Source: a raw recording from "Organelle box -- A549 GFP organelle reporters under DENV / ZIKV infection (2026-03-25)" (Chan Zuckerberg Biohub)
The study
Live A549 human lung adenocarcinoma cells, each well carrying one GFP-tagged organelle marker, were imaged in 3D every 6 h on a spinning-disk confocal in two uninfected wells, a Dengue-infected well and a Zika-infected well.

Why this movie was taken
It is one of 9 fields of the NPM1 marker in Zika well D1, part of a collection made to record organelle markers and label-free cell appearance with and without virus. It was not chosen for what it shows and may be uneventful. Left: GFP-tagged NPM1, a nucleolus marker, as a maximum projection that may not span the cells' whole depth (gamma 0.7, fixed contrast; the brightest parts can saturate). Right: one plane of label-free phase, reconstructed from brightfield, of the same field. Four frames, at 0, 6, 12 and 18 h after the first; filming began a few hours after virus was added, dose not given. Scale 0.353 µm per pixel. No channel reports which cells are infected. Cells can move, divide or detach unseen between frames; bleaching, drift and focus are uncorrected. Comparison movies show uninfected and Dengue wells; fields of one well may overlap and are not independent replicates.

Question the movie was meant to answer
Do the NPM1-GFP signal, the nuclei and the cells' appearance in phase change over 18 h in a Zika-infected well, and does any change differ from that in uninfected wells?

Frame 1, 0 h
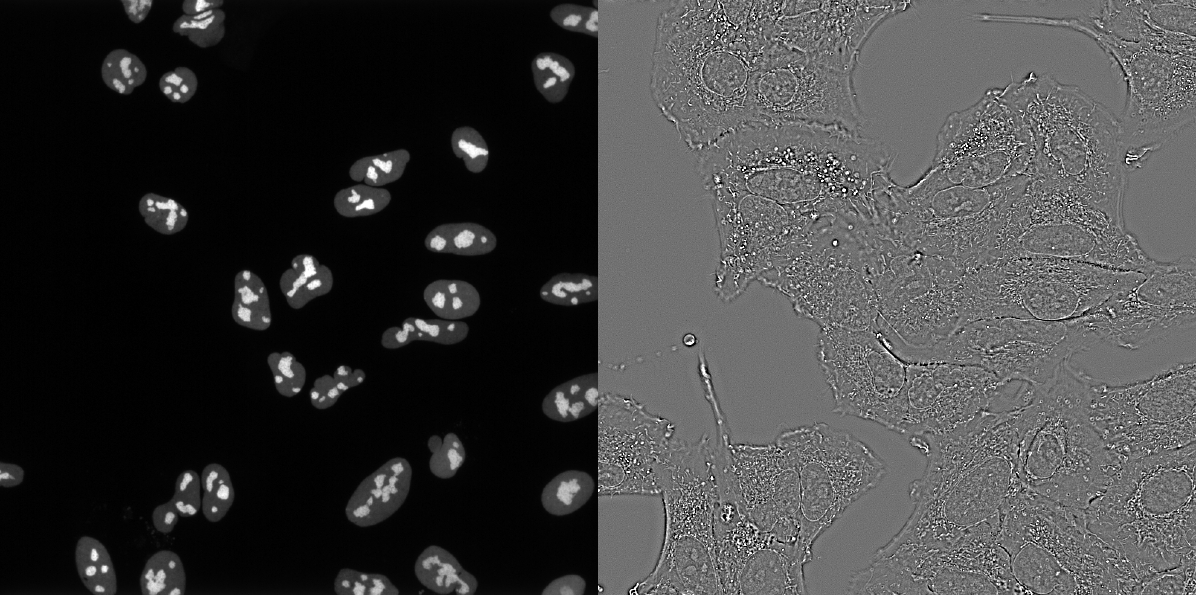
These A549 cells are building ribosomes in their nucleoli, where NPM1 forms much of the outer granular component. NPM1 pentamers bind rRNA and ribosomal proteins and condense with them, while a smaller pool exchanges through the nucleoplasm. The nucleolus's shape and NPM1's partitioning therefore depend on rRNA synthesis: in other work, blocking RNA polymerase I makes nucleoli round up, and several stresses release NPM1 into the nucleoplasm.

Zika replicates on ER membranes in the cytoplasm, but its capsid protein can reach nucleoli, and in infected neural progenitors nucleolar NPM1 fell by about 40% relative to the nucleoplasm (PMC5709411). The experiment asks whether any such change emerges here.

At this point the nucleoli look active. Most nuclei hold several large, irregular, often branched NPM1 bodies above a dim, even nucleoplasm, with almost no cytoplasmic signal, so NPM1 is well retained. Several nuclei are lobed or carry a bud-like bulge. Aneuploid lines such as A549 often show this, and uninfected wells also hold lobed and budded nuclei at this time, so it cannot be credited to virus. The cells are spread and attached in sheets with open gaps, with no widespread rounding or detachment. One cell has refractile vesicles or droplets crowded beside its nucleus, possibly lipid or endolysosomal, and its infection status is unknown. Its nucleus is plain in phase but has no visible NPM1-GFP, so some cells do not carry a detectable marker and their nucleoli go unreported. A labelled nucleus lies just beside it.

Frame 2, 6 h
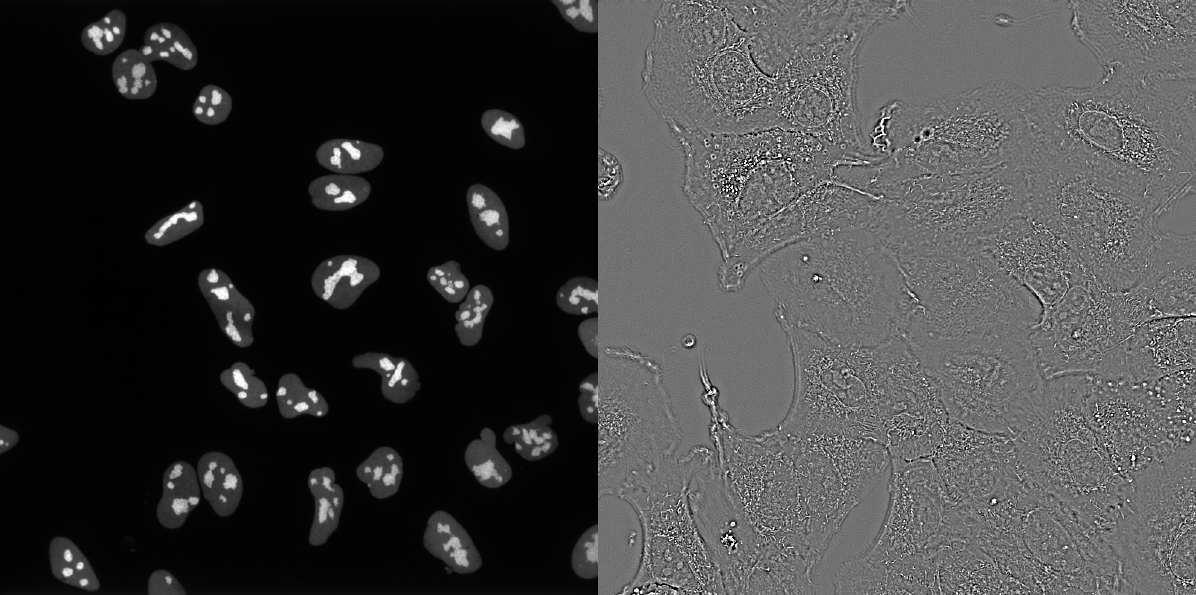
Most cells are still making and holding together nucleoli, with no general sign of nucleolar stress: NPM1 stays in bright, irregular bodies over a dim nucleoplasm, without widespread rounding or release. The exception is a nucleus cut by the field's edge, where nucleolar NPM1 is only about twice the nucleoplasm, against about sevenfold in the typical nucleus. Uninfected wells also contain such faint nuclei, so this may be ordinary variation. Together this argues against early, field-wide disruption but cannot exclude infection in individual cells.

One cell has probably divided. An oval nucleus with three nucleoli is gone, and close by lie two smaller neighbouring nuclei, each with many small NPM1 bodies. Nucleoli disassemble in mitosis and re-form at several rDNA sites before fusing, so daughters typically start this way; mitosis itself fell between frames, and migration could also explain the pair.

In a lobed nucleus nearby, a separate NPM1 body now joins the branched one, suggesting fusion of liquid-like condensates, or overlap in projection. That nucleus has smoothed, another has kept its bud, and a third, elongated before, is now bent into a beak, so nuclear deformation is not simply progressing.

The cells remain spread and have shifted their sheet edges. The droplet-rich, unlabelled cell still has its droplets packed beside the nucleus, with fewer large refractile bodies.

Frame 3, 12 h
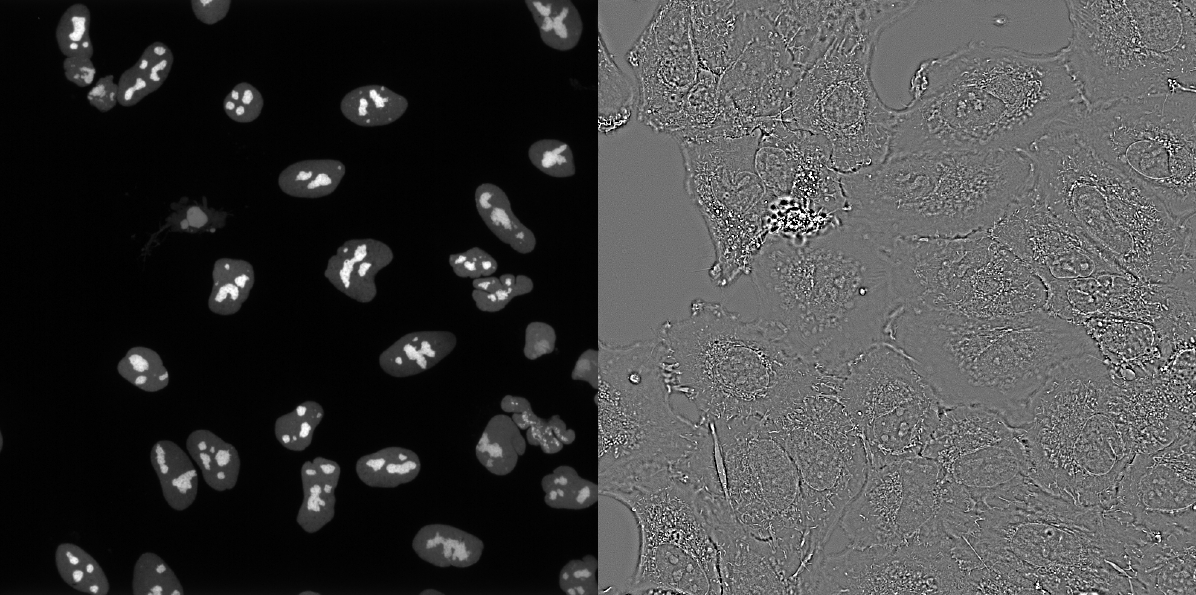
One cell is dying, while most others keep active, NPM1-rich nucleoli. Near the sheet's open edge, where an elongated nucleus with a branched nucleolus lay, NPM1 has shrunk to a dim core with smeared, trailing strands, keeping roughly a quarter of the nucleus's earlier signal, and phase shows a clump of refractile blebs. This is the labelled neighbour of the droplet-rich cell: that cell's droplets lie beside the clump, next to two nuclei without NPM1-GFP where one lay before, so it has probably divided. Blebbing fits apoptosis or secondary necrosis; Zika is one possible cause, as is sporadic death.

The probable daughter pair from 6 h persists. One has fewer, larger NPM1 bodies, consistent with nucleolar fusion, while its partner's nucleus has become deeply lobed, perhaps from faulty mitosis or cytoskeletal force. Another nucleus is strongly lobed with small, scattered NPM1 bodies. Nuclear shape also recovers: the beaked nucleus is now a smooth oval. Elsewhere, two small, irregular nuclei with patchy NPM1 probably replace a single nucleus, suggesting a second division.

The NPM1 bodies that seemed to fuse at 6 h are separate again, which favours overlap in projection then.

Two neighbouring nuclei show only a faint nucleolus in a relatively bright nucleoplasm, about a twofold contrast. One was probably already faint at 6 h, which argues against slow reassembly after mitosis; partial NPM1 release is possible, but similar nuclei occur in uninfected wells from the first frame. These changes are confined to individual cells and cannot be assigned to virus.

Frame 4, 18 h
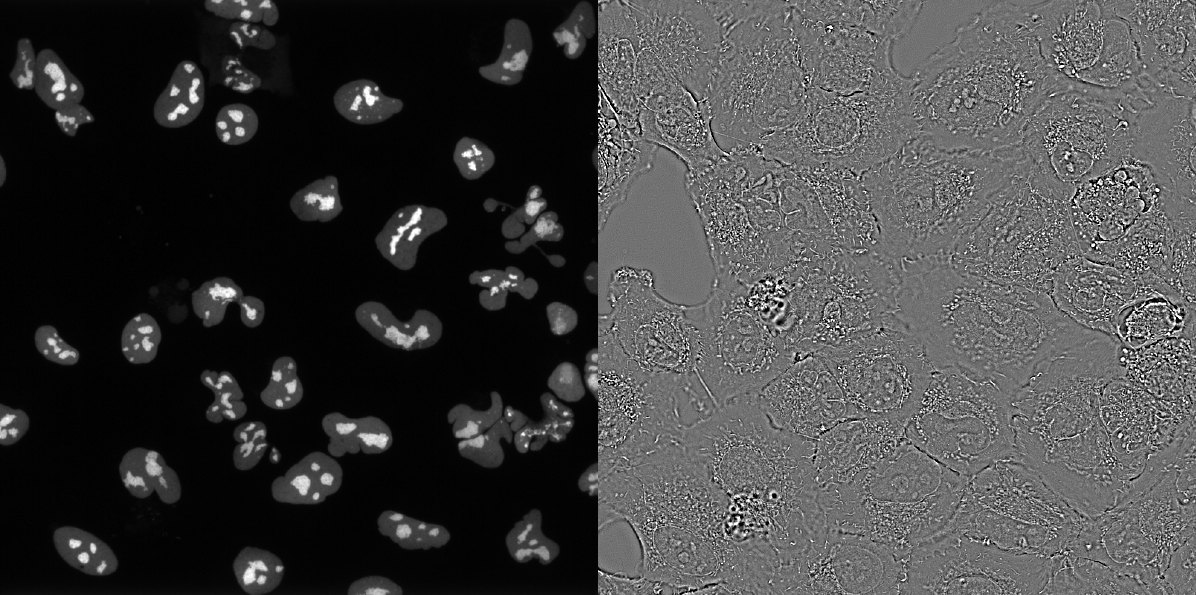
Nuclear deformation has now spread through the field, although most nuclei still keep bright, irregular nucleoli. By outline, 12 of 27 nuclei or touching groups are strongly concave, against 3 of 21 six hours earlier. The oval nucleus at mid-field has bent around a deep notch, another has split into two lobes joined by a bridge, and the large, bulged nucleus is cleft almost in two. The mid-field nucleus was beaked at 6 h and smooth at 12 h, so individual nuclei still change shape reversibly even as more of them deform.

Granular cytoplasm fills some of these notches, so mechanical indentation is plausible. In other work, about 80% of Zika-infected A549 cells cluster replication vesicles on one side of the nucleus by 24 h (PMC13288479), and such a mass could press on it. Mitotic errors or crowding are alternatives. Uninfected wells also hold multilobed nuclei at this time, in one field about as often, but smooth, deep notches in large nuclei are less evident there.

Where an elongated nucleus lay, two lobed nuclear bodies now trail thread-linked bulbs in a cell crowded with large vesicles. Together they keep about that nucleus's area and NPM1 signal, so it has probably broken up or been squeezed, or divided faultily. One faint-nucleolus cell is now compact and refractile, probably stressed or dying, while its faint neighbour shows no such change. The earlier dying cell has probably collapsed into dim fragments, and a second refractile cluster sits beside a notched nucleus. Paired NPM1 patches within cytoplasmic haze suggest late mitosis, and two small nuclei with many thin NPM1 bodies and a micronucleus-like body beside them are probably new daughters, so some cells still divide.

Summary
These A549 cells assemble ribosomes in nucleoli, where NPM1 condenses with rRNA and ribosomal proteins. Sustained rRNA synthesis helps keep those bodies large and irregular, while mitosis disperses them and the daughters rebuild them. Most labelled cells kept this system running for 18 h, with bright nucleoli over a dim nucleoplasm in every frame; a few cells carry no visible NPM1-GFP and are not reported. Meanwhile the sheet closed most of its gaps through spreading, migration and probably division: likely daughter pairs appeared at 6, 12 and 18 h, with a probable late mitosis at 18 h.

Nuclear shape changed more than nucleolar content. A few nuclei were lobed at 0 h and two more became strongly lobed by 12 h; the main change came between 12 and 18 h, when many became notched, kidney-shaped or divided into lobes. At least one nucleus bent, smoothed and bent again. One labelled cell, next to an unlabelled droplet-rich one, was dying at 12 h and had probably become dim fragments by 18 h. Two nuclei had weak nucleolar contrast at 12 h, one probably since 6 h; at 18 h one of these cells was compact and refractile and the other was not. Another cell became crowded with vesicles around thread-linked nuclear bulbs.

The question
This movie answers the question partly. NPM1 localization changes little in most cells: the typical nucleolus stays about six to seven times brighter than the nucleoplasm from 0 to 18 h, with faint contrast in only one or two nuclei from 6 h on. Nuclei become more deformed, with strongly concave outlines in 4 of 17 nuclei or touching groups at 0 h, 3 of 21 at 12 h and 12 of 27 at 18 h. In phase, the sheet fills in; blebbing appears at 12 h, and a vesicle-filled cell, a compact refractile cell and refractile clusters at 18 h.

Three uninfected fields from two wells set limits on what is special here. They also fill their gaps, divide, show an occasional refractile cell and contain faint-nucleolus nuclei, some from the first frame, so none of these is specific to the Zika well. Typical NPM1 contrast is similar. Multilobed nuclei occur there too: strongly concave outlines at 18 h numbered 1 of 21, 5 of 22 and 7 of 20, and the last field had many from the start. A second Zika field reached 6 of 19, and one Dengue field 3 of 21. The rise in deformation by 18 h, with smooth deep notches in large nuclei and the thread-linked nucleus in a vesicle-filled cell, is therefore the likeliest difference, but it overlaps uninfected variation and rests on few fields. Zika is a plausible cause; crowding, mitotic errors and well differences remain possible, and no channel identifies infected cells.

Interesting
1. Nuclear deformation may have two origins. Some notched nuclei keep large nucleoli, with granular cytoplasm in the notch of some, suggesting indentation from outside; several multilobed ones hold many small NPM1 bodies, suggesting faulty mitotic exit, and similar multilobed nuclei appear in uninfected wells. I am moderately sure of the pattern, less of the causes. Imaging every few minutes with labelled DNA, lamin and ER, then staining for viral envelope or NS proteins, would separate them.

2. Faint nucleoli do not by themselves predict death. Of two faint nuclei at 12 h, one probably belongs to the compact cell at 18 h, but its neighbour, probably faint since 6 h, showed no such change, and uninfected wells contain such nuclei. In other work Zika lowered nucleolar NPM1 in neural progenitors (PMC5709411), so a viral effect in single cells stays possible. Confidence is low with two cells. Following NPM1 partitioning with a caspase reporter, nascent-rRNA labelling and viral staining would test it.

3. The thread-linked nuclear bulbs at 18 h could be chromatin bridges and micronuclei, or nuclear lobes squeezed between vesicles. The two bodies together keep the area and NPM1 signal of the one elongated nucleus seen before, which fits breakage or squeezing, though a faulty division is not excluded. DNA, lamin, and ER or endolysosomal labels in 3D, with viral staining, would distinguish these and test whether the vacuolation is virus-linked.

